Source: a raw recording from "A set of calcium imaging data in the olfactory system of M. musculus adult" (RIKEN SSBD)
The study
Two-photon GCaMP imaging in living adult mice of olfactory sensory neurons, their axon terminals in glomeruli, and mitral/tufted cells, comparing activity during nasal airflow and during odors at several dilutions.

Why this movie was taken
It is one recording of many, the blank (no odor, inferred from the file name) trial of a concentration series with acetophenone and guaiacol. The mouse is tracheotomized, with artificial sniffing, one cycle per 0.6 s (inferred). GCaMP3 reports calcium in mitral/tufted cells (dendrites in glomeruli, inferred). Both panels show the same 505 x 24 µm strip, 0.66 µm per pixel, enlarged 3x. Top: fluorescence in gray, fixed contrast, gamma 0.8, lightly smoothed. Bottom: dF/F against the mean of 48-53 s, 4 µm blur, offset not subtracted: black no change, red +30%, yellow +80%, white +150% or more, blue -25%, cyan -50%. 198 frames, 0.111 s apart, each the mean of 3 scans, cover 48.0 to 69.8 s of a 73 s recording. Stimulus times and sniff phase are not recorded; odor trials in the series are inferred to start at about 55 s. There is no motion or bleaching correction, so shifts in position or focus can appear as dF/F changes. No structures are labelled.

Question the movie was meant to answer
With no odor given, does the calcium signal along the strip change over time, and if so where and with what timing?

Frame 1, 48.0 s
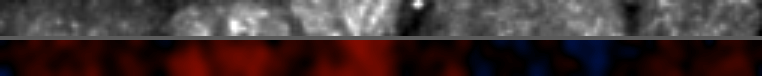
Mitral and tufted cells, the olfactory bulb's output neurons, each send an apical dendrite into a glomerulus, where it branches into a tuft and receives glutamate from sensory axons that express a single odorant receptor. Periglomerular and short-axon cells inhibit these tufts. In other work, airflow alone drives sensory axons in roughly half of glomeruli, with strengths that differ between them [PMC13116878], so even clean air can excite some tufts in time with sniffing. Here artificial sniffing draws air through the nose about every 0.6 s, sampled some five times per cycle. This presumed blank trial tests what the dendrites do without odor; GCaMP3, which is slow, will blur fast spiking into smoother calcium waves.

The strip probably cuts several glomeruli. Two adjacent, brightly fluorescent territories, each roughly 70-80 µm across, have the size and mottled texture of dendritic tufts, and the dark gaps farther along may be blood vessels or glomerular borders. Brightness alone could reflect GCaMP3 expression rather than activity. But these two territories sit about 8-10% above their own 48-53 s mean, against about 3% at either end of the strip, while the region beyond the first gap is near its mean and slightly below it toward the second gap. Because detector offset is left in, such percentages understate the real change. Calcium is therefore probably uneven across glomeruli already, perhaps caught at one sniff phase, although a single frame cannot exclude a focus shift.

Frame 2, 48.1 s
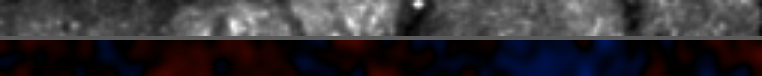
Calcium is falling in both bright tufts, by a similar amount, about 7% of their mean within 0.11 s. The tuft beside the first dark gap loses nearly all its excess, while its neighbour stays about 3% raised. Both ends of the strip and the region beyond the gap fall too, but only by about 3%, so the dip is shared in direction and strongest where the two tufts are.

If this is neural, the mitral/tufted dendrites are probably leaving the excited part of a sniff cycle as receptor input wanes and local inhibition acts. The speed does not rule that out: GCaMP3 itself releases calcium with a half-time near 0.13 s at body temperature [PMC4630588], and returning to a mean taken over whole sniffs is not a full return to rest. A small shift of tissue or focus, or noise, could still contribute. One step cannot separate these; a return of the same pattern about every 0.6 s would favour sniff-driven activity.

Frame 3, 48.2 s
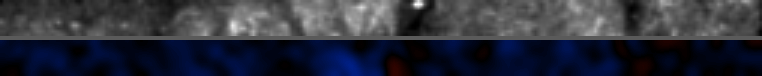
The mitral/tufted tufts have now dropped below their baseline mean. The one beside the first dark gap falls furthest, to about 6% below overall and 11% in its deepest part; its neighbour reaches about 4% below. The region beyond the gap stays about 4% below its mean, and the near end joins at about 3% below, so nearly the whole strip now shares the dip, only the far end staying close to its mean.

If this is calcium, the tufts are probably reaching the trough of a sniff cycle, with weak receptor drive and perhaps periglomerular inhibition holding them down. A shared dip is what one airflow reaching many glomeruli would give, but also what a small focus change would give. A faintly raised spot at the edge of the dark gap, right beside the deepest dip, could mark a slight tissue shift, although the tuft texture stays in place. Because the mouse breathes through a tracheal opening, its breathing is separate from the artificial sniff, so a rhythm at 0.6 s would point to the nasal airflow rather than to breathing movement; airflow-locked movement would remain possible.

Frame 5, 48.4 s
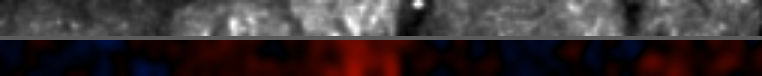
The mitral/tufted dendrites in the glomerulus beside the first dark gap have swung from a calcium trough to a rise within about 0.2 s. At first only small patches of this tuft recover; in the last 0.1 s the whole tuft brightens together, to about 8% above its mean and 14% in its strongest part. Its bright neighbour bottomed out a sample later, at 6% below, and then rises by a similar amount, so it has only reached 3% above. Tissue past the second gap is about 4% up, while the region between the gaps merely returns to its mean.

Receptor axons driven by the airflow are probably releasing glutamate again, depolarizing the tufts and letting calcium in, with strength and timing differing between glomeruli. GCaMP3 can plausibly rise this fast. The increase stops sharply at the gap, and the bright spot inside the gap keeps its place, which argues against sideways motion but not by itself against a focus shift. High-low-high within 0.45 s is compatible with a 0.6 s sniff rhythm, but does not yet establish one.

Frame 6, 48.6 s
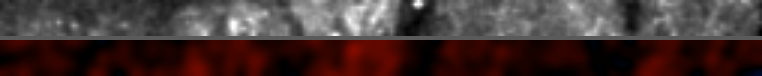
Calcium elevation is now shared by most mitral/tufted dendrites along the strip, rather than dominated by the glomerulus beside the first dark gap. That tuft has stopped climbing and holds about 8% above its mean. Over the same 0.11 s its bright neighbour doubles its rise to about 6%, the dimmer tissue at the near end comes up from just below its mean to 3% above, and the region between the gaps rises to about 4% above.

One reading is that airflow-driven receptor input reaches the tufts at different latencies, or that weaker tufts need longer to build up detectable calcium. Spillover of out-of-focus neuropil fluorescence, or a slight focus change, could also give so broad and shallow a rise. The first gap rises only about 2%, but its dim signal with the offset left in makes it a poor control. About 0.56 s after the first frame, nearly one sniff cycle, the bright tufts are raised again. The region past the gap, at or below its mean then, is raised now, so the match is only partial.

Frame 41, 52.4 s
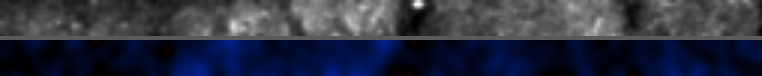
The mitral/tufted tufts are still cycling four seconds later, with no sustained rise or loss of calcium in the two bright glomeruli. Their dendrites now sit at a trough, about 7% below their mean. They had peaked about 7-8% above it 0.2-0.3 s earlier, and the preceding trough was about 0.55 s ago. That interval fits the 0.6 s sniff within sampling error, and every sniff since 48.6 s has produced such a wave, so airflow-driven receptor input is the likeliest source. The bright tuft farther from the gap runs consistently about 0.04 s behind its neighbour.

Other glomeruli answer more variably. The region between the gaps gave stronger waves from about 50.3 to 51.7 s, peaking 6-7% above its mean, then weakened, while tissue beyond the second gap slid below its mean from about 51 s and stayed there through the latest peak. Because the baseline averages over peaks and troughs, dipping below it need not mean inhibition. The tuft texture stays in place, and the bright spot inside the first gap hardly pulses with the sniff, so lateral movement explains little; a focus movement confined to the tufts cannot be fully excluded.

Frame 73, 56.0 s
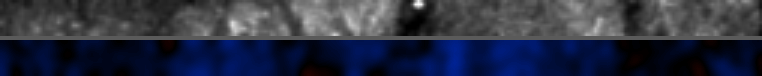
The mitral/tufted dendrites keep their sniff-period rhythm, but from about 55.2 s a slow fall in calcium sets in beneath it over much of the strip, sparing the glomerulus beside the first dark gap. That tuft still goes from 5-8% below its mean to about 8% above within 0.2 s and back again by 56.0 s. Its bright neighbour peaks nearly in step but around a falling level, barely passing its mean and reaching 11% below in the trough at 55.5 s. The region between the gaps changes most abruptly: at 54.0-54.5 s it gave strong sniff waves, up to 9% above its mean, yet by 56.0 s it is 8% below with little rhythm left. The near end sinks slightly. Tissue beyond the second gap had one brief 6% wave at 53.3 s and is otherwise near its mean.

The affected glomeruli probably receive less excitation or more inhibition. The onset lies close to the inferred odor time of about 55 s, so even a blank may deliver something here, such as a flow change, solvent or residual odor. Steady bleaching would not spare one tuft or begin so suddenly, and the waves persisting in the spared tuft argue against a strip-wide focus shift. There is no sustained rise, but the strip is not unchanged.

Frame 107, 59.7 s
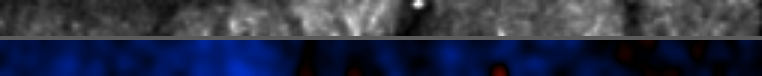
Mitral/tufted dendrites still follow the sniff, but the slow fall that began near 55 s has persisted through this whole interval in several glomeruli. The bright tuft farther from the first gap cycles around a level about 6-7% below its earlier mean: its peaks reach only that mean or less, its troughs 11-14% below. Its waves are nearly as large as before, so the level has dropped more than the sniff response. The near end and the region between the gaps are also 4-6% low, the latter slowly recovering. The tuft beside the gap does the opposite, its average rising about 3% near 57-58.5 s with peaks of 10-11%, before easing to 7-9% peaks at 59.3-59.4 s.

Such opposed shifts in neighbouring glomeruli fit changed receptor input or inhibition better than bleaching. Strong lateral inhibition in the bulb is sparse and uneven [PMC6367436], so it could spare one tuft, but weaker receptor drive is as likely. A small spot at the strip's edge between the gaps brightens from 59.4 s, by about 10%, and stays up through the 59.7 s trough; it may be local calcium entry in one process or a structure shifted into view. No glomerulus-wide sustained rise follows, only this modest, mixed change.

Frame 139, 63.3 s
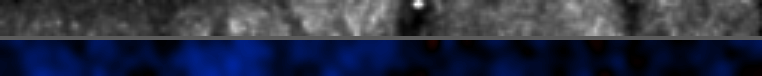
The depressed glomeruli have recovered: mitral/tufted dendrites along most of the strip are back near their earlier level while cycling with the sniff. In the bright tuft farther from the gap, peaks stay within about 2% of the mean until 61.2 s, then rise to about 4% at 61.8 s and 6% at 62.9 s. The near end returns over the same second, and the region between the gaps climbs more gradually. The tuft beside the gap, which had not been depressed, keeps peaks of 5-9%. Tissue beyond the second gap shows clear waves of its own, 4-5% at 60.5 and 61.1 s, then quietens.

The depression therefore lasted roughly six seconds and reversed within about one, far longer than a sniff but like a step in what the nose or circuit received. That reversal rules out bleaching and one-way focus drift as its main cause. In the latest cycle both bright tufts rise together and trough together at 7-10% below their mean; the tuft beside the gap still falls slightly first. The small edge spot faded soon after 60.0 s, so it was transient, from local calcium or a shift. No sustained rise appears.

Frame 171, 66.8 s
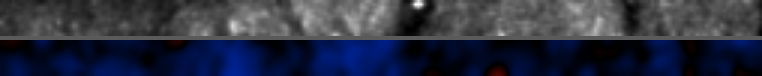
The mitral/tufted dendrites in both bright glomeruli still rise and fall together with the sniff, at much the same strength as at 63.3 s, so the neighbour's recovery has lasted. In the latest cycle both tufts go from about 9% below their mean to 4% above within about 0.2 s, hold for one sample, then fall to another trough about 0.55 s after the first. The tuft beside the gap again drops first. Tissue between the gaps peaks weakly, at about 2%, a sample later. Dendrites beyond the second gap gave clear waves of 4-7% between about 64 and 65.5 s, then fell silent and sit about 3-4% low through the last sniff, so their engagement comes and goes over seconds. Airflow-driven receptor input that differs between glomeruli remains the likeliest source.

A small spot at the strip's edge between the gaps, in the same place as the one at 59.7 s, rises from about 66.3 s to some 15% above its mean and is still about 8% up in the trough. Its persistence through the sniff makes a structure shifting into view likelier than sniff-driven calcium, though slow calcium in one small process is possible. No sustained glomerular response appears, as expected without odor.

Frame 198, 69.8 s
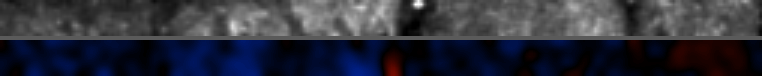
The mitral/tufted dendrites beyond the second gap, silent at 66.8 s, now give the strongest waves seen there, and lead. They are up about 8% by 68.8 s and again by 69.4 s, each time 0.1-0.2 s before both bright tufts have peaked, and between these two sniffs they stay 3% raised instead of falling below their mean. They then decline gradually to about 2% above at 69.8 s. The bright tufts keep their usual cycle, from 6-7% below the mean to about 7-8% above and back within 0.6 s, the one beside the first gap rising first. The tuft farther from the gap had a weaker spell at about 67-68.4 s, when the region between the gaps briefly gave waves of 6-7%; that region gains little now.

This far glomerulus probably received a burst of receptor input or a brief release from inhibition over two sniffs. Its different timing argues against one focus movement explaining everything, though a local shift is possible: a small spot at the first gap's edge, about 13% up, stays raised into the trough, suggesting slight movement. Overall, activity without odor is rhythmic in the two bright glomeruli and intermittent elsewhere, with a slow, reversible depression of several glomeruli from about 55 to 61.5 s and no sustained odor-like rise.

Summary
Receptor axons excite mitral/tufted dendrites within glomeruli, while periglomerular and short-axon cells restrain them. In other work airflow alone stimulates the axons of about half of glomeruli [PMC13116878], which would give each artificial sniff a calcium wave without odor. Here the two bright presumed glomeruli do this at every sniff for 21.8 s, 36 waves at 0.60 s, swinging typically from about 8% below to 7% above their mean (more in reality, since detector offset is left in). Weaker waves at the same period run through the other regions, each with a steady phase: the far end leads the tuft beside the first gap by about 0.04 s, and the other bright tuft, the region between the gaps and the near end follow it by about 0.04, 0.05 and 0.08 s.

From about 55.2 to 61.7 s a slow depression lies beneath this rhythm. The bright tuft farther from the gap falls about 6%, the region between the gaps about 5% and the near end about 4%, while the tuft beside the gap rises slightly, by up to 3%, and the far end hardly changes. In the depressed bright tuft the waves stay almost full size around the lower level; between the gaps they shrink to about half. Recovery takes about a second in that tuft and longer between the gaps. The far region and the region between the gaps also join and drop out over seconds.

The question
Yes, with no odor given the signal changes over time, on two scales: a sniff-period wave, strongest in the two bright glomeruli and with its own phase in each region, and one slow, region-specific depression of about six seconds. Neither includes a sustained odor-like rise: in the acetophenone and guaiacol trials opened for comparison, some glomeruli rise 30-70% for seconds. But the depression occupies the same 55-61.5 s window as those odor responses, so this trial was probably not free of a stimulus-timed event.

Lateral tissue movement was far too small to explain the waves, and the bright spot in the first gap pulses by only about 1% at the sniff period, against 13-15% in equally bright parts of the tufts. That, with the differing phases, makes neural calcium likely; focus movement is not fully excluded, and sniff phase and valve times are not recorded.

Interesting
The depression resembles a faint acetophenone response in two places: in both acetophenone trials the same bright tuft falls about 20% and the one beside the gap rises 50-65% in that window. Residual acetophenone in the line could do this. The match is incomplete, since the region between the gaps rises with acetophenone but falls here, so a flow change or solvent at the valve switch is also possible. In other work suppressed tuft calcium usually came with reduced glutamate input [PMC8059884], which favours weaker receptor drive over lateral inhibition, but nothing here measures either. Repeated blanks after a long flush, with logged valve times and receptor-axon or glutamate imaging, would separate these.

The fixed order of glomeruli within a sniff may reflect receptor-specific latencies to airflow or different mixes of tufted and mitral dendrites. The lags are below one sample, so I trust their order more than their size. Faster imaging with recorded sniff phase, while varying airflow, would test it.

The far glomerulus gave its largest waves over two sniffs near 68.8 and 69.4 s, and smaller spells earlier, as at 53.3 and 64-65.5 s. These may be bursts of input or brief disinhibition; their cause is open. Longer blanks and pauses in sniffing would show whether they depend on airflow.

